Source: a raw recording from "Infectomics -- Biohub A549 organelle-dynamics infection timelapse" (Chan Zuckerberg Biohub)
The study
Live A549 human lung adenocarcinoma cells carrying fluorescent reporters were filmed on Mantis, a combined label-free and light-sheet fluorescence microscope, under three conditions: uninfected (well B2), dengue virus at MOI 5 (B3) and Zika virus at MOI 5 (B4), 81 fields each.

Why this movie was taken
It is one of the Zika fields in a collection made to record cell and organelle dynamics during infection; nobody chose it for what it shows, and it may be uneventful. Left panel: fluorescence, green = CAAX-mScarlet (plasma membrane), magenta = H2B-IFP (nucleus). Right panel: label-free phase of the same field, a single plane. No channel reports which cells are infected. There are 11 frames, 120 min apart, from 5 h to 25 h after infection (taking the archive's 'hours post perturbation' as the first frame); virus was added before filming. Scale 0.260 µm per pixel. The fluorescence is a projection that may not span the cells' whole depth, shown with gamma 0.7 and fixed contrast; the brightest parts can saturate. Bleaching, drift and focus are uncorrected. Fields of one well may overlap, so they are not independent replicates.

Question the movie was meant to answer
Do the shape, membrane, nuclei, number or arrangement of the cells change between 5 h and 25 h after Zika virus infection, and if so how and when?

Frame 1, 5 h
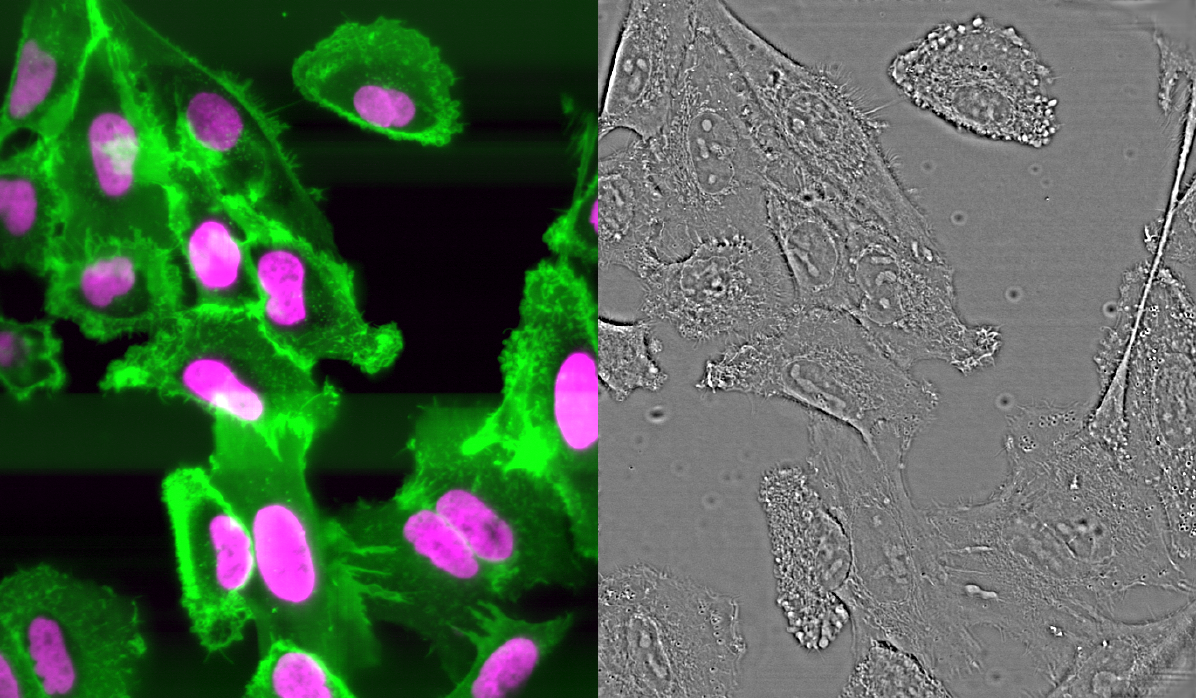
These are A549 cells, a lung adenocarcinoma line that grows as an adherent epithelial sheet, crawls on actin-driven protrusions and divides about once a day. CAAX-mScarlet, anchored by its lipid tail mainly to the inner face of the plasma membrane, reports outlines, ruffles and contacts; H2B-IFP, built into nucleosomes, reports chromatin. In other work, Zika enters by endocytosis, replicates on remodelled ER, and can cause perinuclear vacuolation, altered proliferation and death, often only after a day or more. The movie asks whether such changes emerge by 25 h. At 5 h, infected cells would probably still be translating and starting to copy the viral genome, but nothing here identifies them.

The population looks alive and subconfluent. Cells in the upper cluster share membrane-rich borders, while its free edges and the isolated cell above the gap carry ruffles and fine spikes, consistent with active adhesion and migration. Most nuclei are smooth and in interphase, with nucleoli visible in phase and no condensed mitotic or fragmented chromatin. One nucleus in the cluster is notched, and two lower down press together in what may be a binucleate cell or overlapping neighbours. The isolated cell's H2B shows a notch crossed by a bright seam, so its nucleus is folded or is really two overlapping nuclei. A few cells are compact with coarse, beaded margins, and a tall right-hand cell already holds phase-dense granules; this variation exists at the start and cannot be assigned to virus.

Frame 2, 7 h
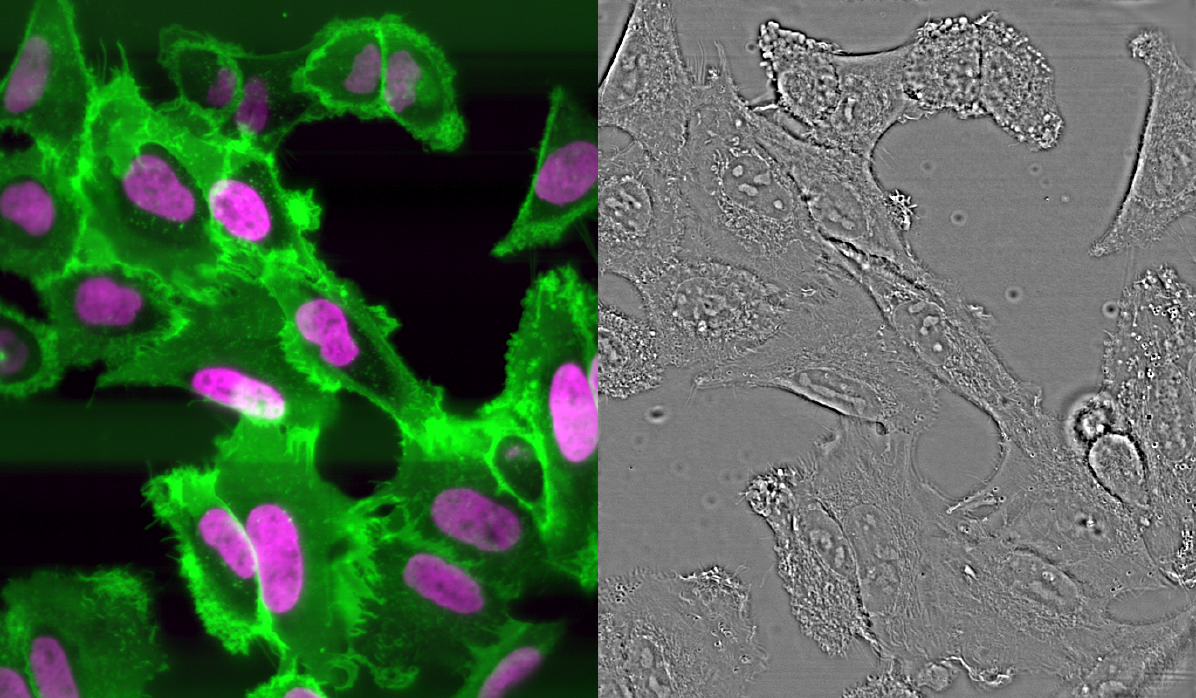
The cells are rearranging quickly by migration, and the free cells are joining the sheet. The cell with the notched nucleus has stretched across the gap, turning its ruffled tip into a long process that meets the right-hand group and encloses a small cell-free hole; actin-driven protrusion followed by contact formation would explain this.

The dim-nucleus cell formerly at the cluster's free edge has probably divided. Its single smooth nucleus is gone, and two small, dim nuclei, together no larger than the old one, now lie just beyond the edge; mitosis would fit within 2 h, although it was not caught. The isolated cell above the gap now appears as two, with a membrane border between two nuclei. Here division is less certain, because the seam in its H2B at 5 h may already have been two overlapping nuclei; a late cytokinesis or two cells sliding apart would fit as well. The paired nuclei lower down have separated, favouring two neighbouring cells over one binucleate cell.

Among the right-hand cells, an oval membrane-bounded body has appeared with only a small, weak H2B focus, next to a phase-dense blebbed sphere. It may be a dying or engulfed cell, but a single such body cannot be attributed to Zika.

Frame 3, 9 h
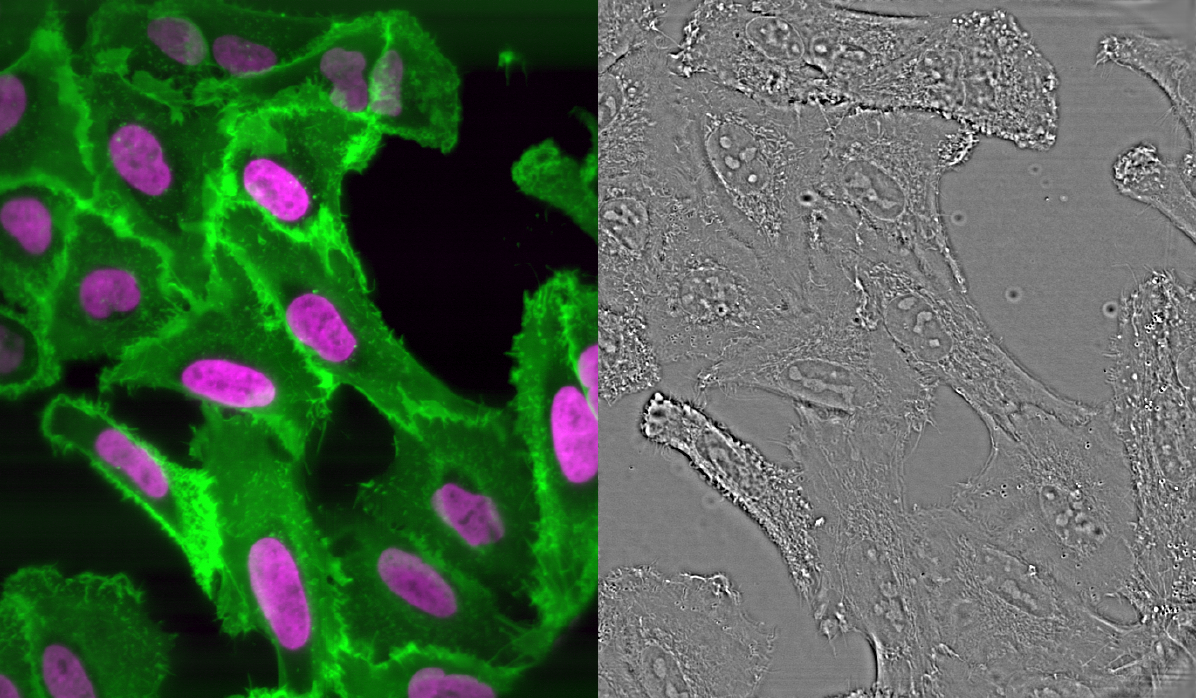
The cells are still spreading and migrating, with no collective rounding or collapse. The clearest mover is the lower cell that had been pressed against a neighbour: its nucleus has shifted about 32 µm, and its body has become a narrow, polarised strip. This confirms two cells rather than one binucleate cell, and probably reflects actin-driven advance with myosin-driven retraction.

The two pairs above the gap have flattened and drawn against the main sheet, narrowing the cleft, while the triangular cell opposite has moved largely out of view. The bridging cell keeps its process against the lower group. The broad membrane-rich junction that linked it with the tall right-hand cell has thinned to a narrow contact, so the joined cells keep remodelling their borders without fully letting go.

The bridging cell's notched nucleus is now nearly oval, whereas a lower neighbour's has become folded, suggesting changing mechanical load rather than lasting damage. The oval body and blebbed sphere are gone; detachment, engulfment or drift could explain this. H2B shows no mitotic figures, and nothing points specifically to Zika.

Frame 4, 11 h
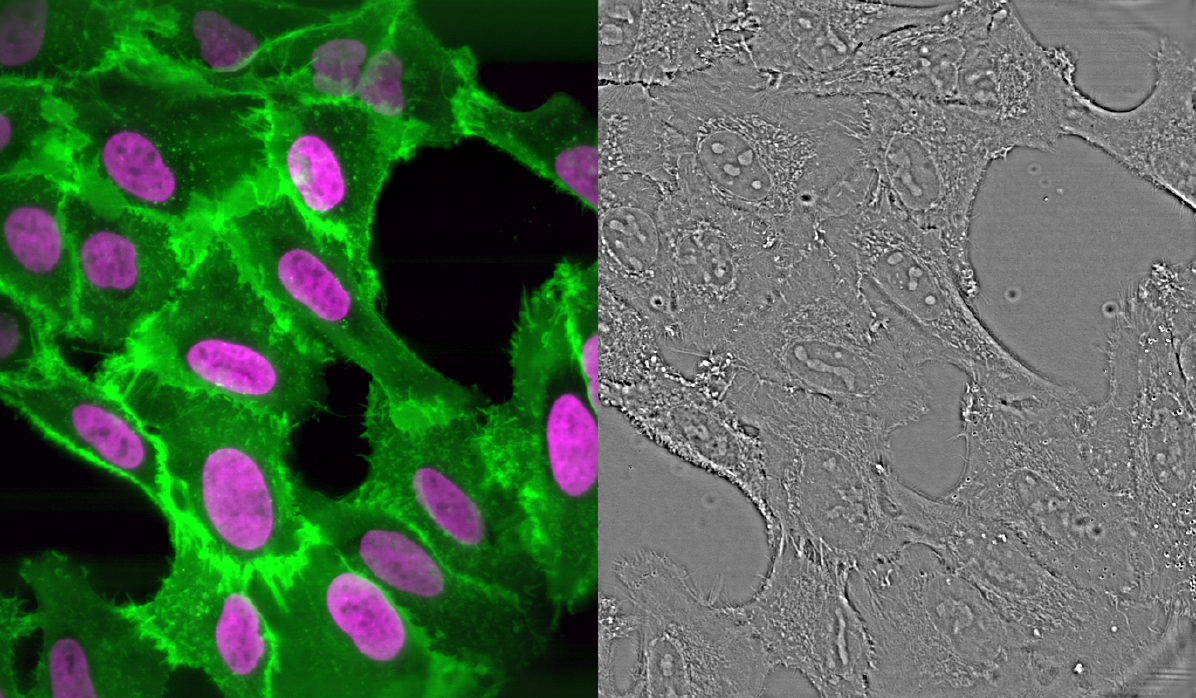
The cells are knitting into a more continuous sheet, by spreading and forming contacts rather than rounding up. The narrow strip cell has flattened against its neighbours at both ends, losing much of its phase-dense texture. The cell beside it has advanced about 26 µm into the space between the strip cell and the cell above. Its nucleus has changed from narrow to broad and oval, probably because the cell spread and its lateral squeezing relaxed.

Behind it, a comb of CAAX-rich fingers joins it to cells arriving from below; interdigitated contacts or stretched retraction fibres would both fit. Another cell, perhaps the triangular one returning, has reached the upper sheet and bridged the large gap. The gap's smooth, concave edges suggest actomyosin tension between anchored contacts.

The folded lower nucleus is smooth again, supporting reversible deformation. H2B shows no mitosis or fragmentation, so the added nuclei more likely reflect migration into view. At 11 h no distinctly Zika-related change is evident.

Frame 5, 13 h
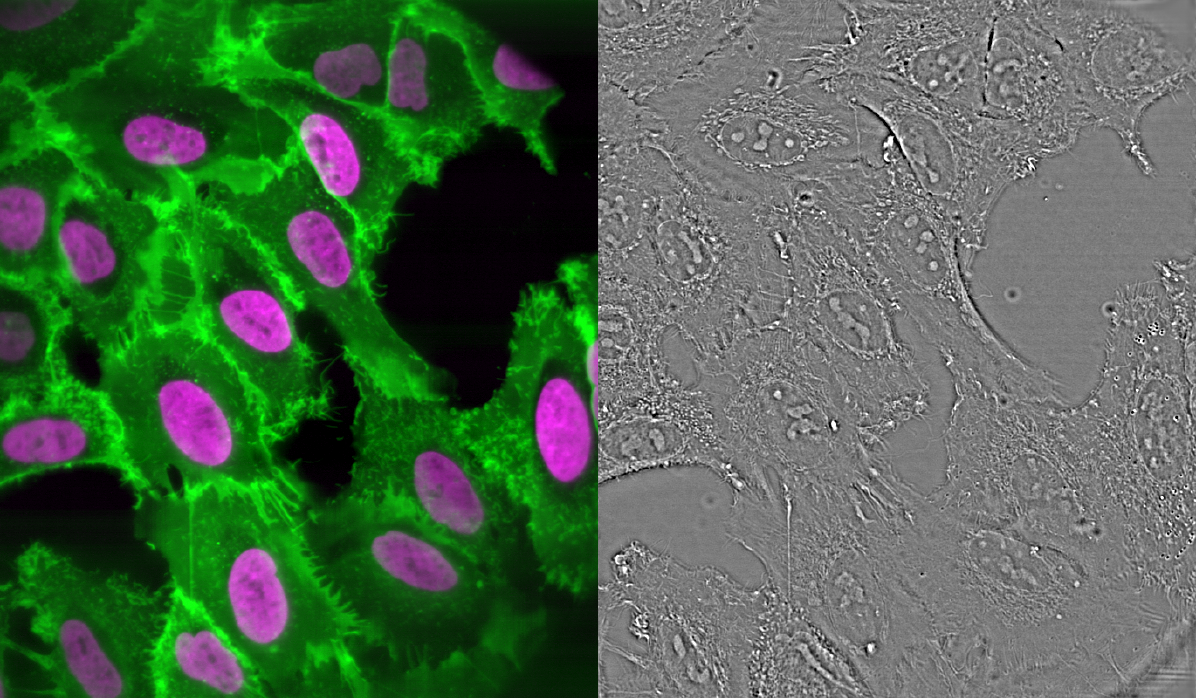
The sheet is still fluid: cells keep crawling past one another and break contacts about as readily as they make them. The broad-nucleus cell has advanced about another 23 µm into the sheet, while the former strip cell has shifted away from it, its nucleus turning to lie along the remaining gap. Fine CAAX-positive strands now span a widening space between two upper neighbours, and a long straight thread trails between cells lower down. These are probably retraction fibres, held by residual adhesions as the cell bodies separate, though intercellular nanotubes could look similar.

The bridge across the large gap was temporary. Its cell appears to have withdrawn toward the upper sheet, leaving a spiky tail probably produced by rear retraction. The older bridging process remains attached to the lower group.

An upper nucleus that was already two-lobed at 9 h stays notched beside a membrane-rich border, consistent with local squeezing or a lasting lobed shape. H2B shows neither mitosis nor fragmentation. The tall right-hand cell still contains the conspicuous phase-dense granules it has carried since 5 h, possibly lipid droplets or vesicles; their presence from the start gives no sign of a response building up with infection.

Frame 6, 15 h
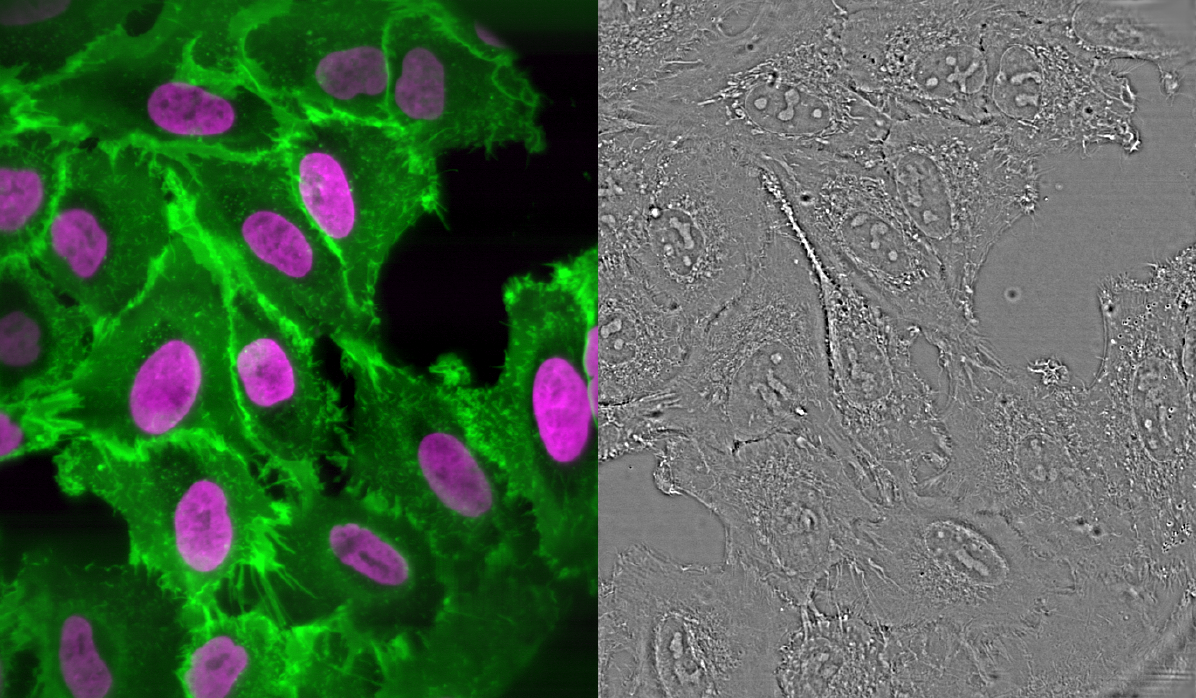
The cells are trading neighbours while keeping the sheet joined. The bright-nucleus cell beside the small central gap has been squeezed into a wedge: its nucleus has shifted about 14 µm toward the lower cells and become shorter and more compact, while a phase-dense, CAAX-rich ridge trails the other way. Rear retraction with lateral crowding would explain this; its chromatin is not condensed, so it is not visibly entering mitosis.

Its left neighbour has spread into the space that fine strands spanned at 13 h. The strands and the long lower thread are gone, which favours short-lived retraction fibres over lasting nanotubes. A lower cell has advanced about 23 µm behind it, leaving fresh CAAX-rich fibres.

The bridge beside the large gap has narrowed but still holds. At its far end sits a new blebbed, CAAX-rich tuft without H2B, perhaps a ruffle or membrane left by retraction. One lower nucleus has a dark H2B slit matching an elongated nucleolus in phase, not fragmentation. Nothing distinctly Zika-related is evident.

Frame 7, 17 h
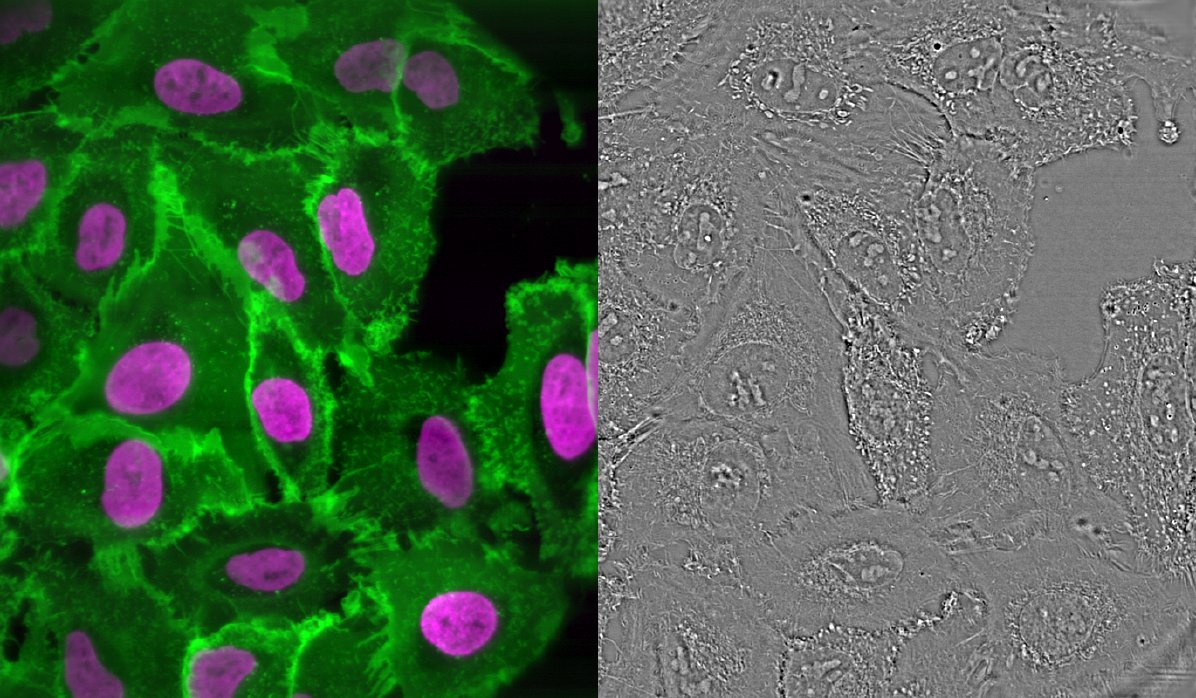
The cells are closing the small spaces left in the sheet by spreading and crawling, not by dividing. The compact, bright-nucleus cell has slid about 11 µm farther down between its neighbours and become a narrow diamond with CAAX-rich flanks. The small central gap beside it has shrunk to slits. Its body is now densely granular in phase, probably because narrowing made it thicker and crowded its organelles; early virus-related stress or a later mitotic entry cannot be excluded, though its chromatin is uncondensed.

The two cells below have both moved, about 21 and 27 µm toward the lower-left gap, which is now covered. Their comb of CAAX-rich fibres is mostly gone, as expected of retraction fibres. A bright-nucleus cell has arrived behind them, too large and far from any divided cell to be an obvious daughter.

The bridge tuft has gone, favouring a transient structure. No H2B fragmentation or clear Zika effect is visible.

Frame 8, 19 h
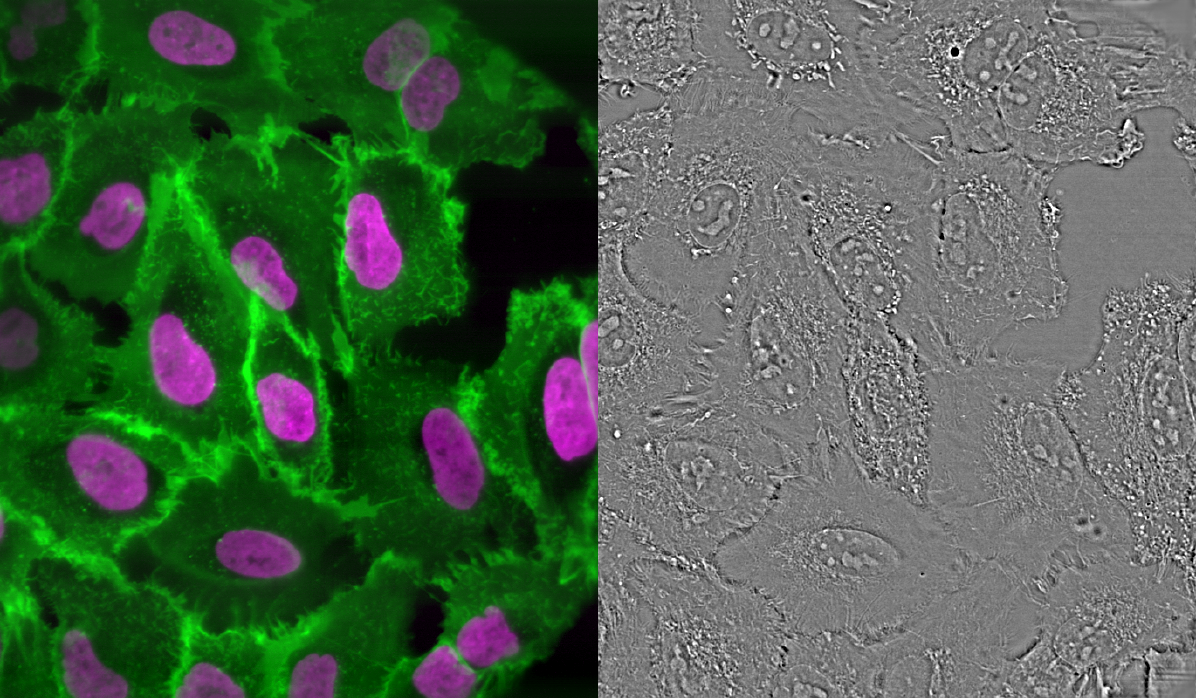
The sheet is loosening again in places, and the first strong candidate for a division since 7 h has appeared. At the lower-right margin, the cell with the large, round, bright nucleus has been replaced by two smaller nuclei of similar H2B brightness, side by side with membrane between them. Its large nucleus would fit replicated DNA, and mitosis could finish between frames. No mitotic figure was caught, so two cells arriving as the first left remains possible. The narrower, reshaped territory leaves open substrate nearby.

The broad-nucleus cell has narrowed, and its nucleus has turned and elongated, while new holes separate it from its left neighbours; probably rear retraction outpaced spreading. More holes opened along the upper border, so the 17 h closure was partly temporary. The lower oval-nucleus cell has spread beneath the diamond cell, and another has advanced into the large gap.

The diamond cell stays granular and uncondensed, weakening imminent mitosis. Proliferation probably continues, with no distinct Zika effect.

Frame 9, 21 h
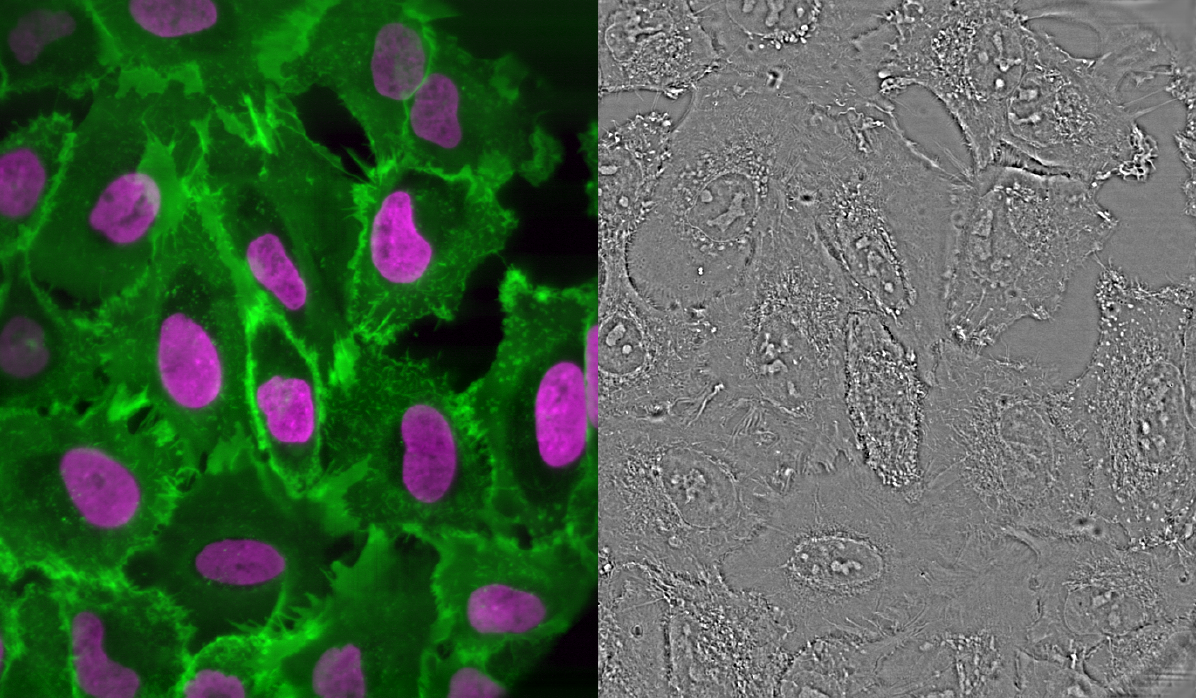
The cells keep remodelling the sheet by pulling and spreading, and the likely division at the lower-right margin now looks stronger. The two candidate daughter nuclei have moved from about 14 to at least 21 µm apart, the lower one being partly out of view, and the upper one is larger, smoother and more oval, as expected when daughters regrow their nuclei and respread. Two separate arrivals still cannot be excluded.

The cell above the large gap has shifted its nucleus about 7 µm toward open substrate and sent ruffles down to the cell below, narrowing the gap. Its nucleus is now indented on the free-edge side, probably from uneven cytoskeletal load. Behind it a larger hole has opened, crossed by CAAX-rich strands that are probably retraction fibres. The holes left of the broad-nucleus cell have largely closed, so that loosening was temporary.

The diamond cell remains confined, densely granular and uncondensed; persistent crowding or stress would both fit. No H2B fragmentation, collective rounding or recognisable Zika effect is visible.

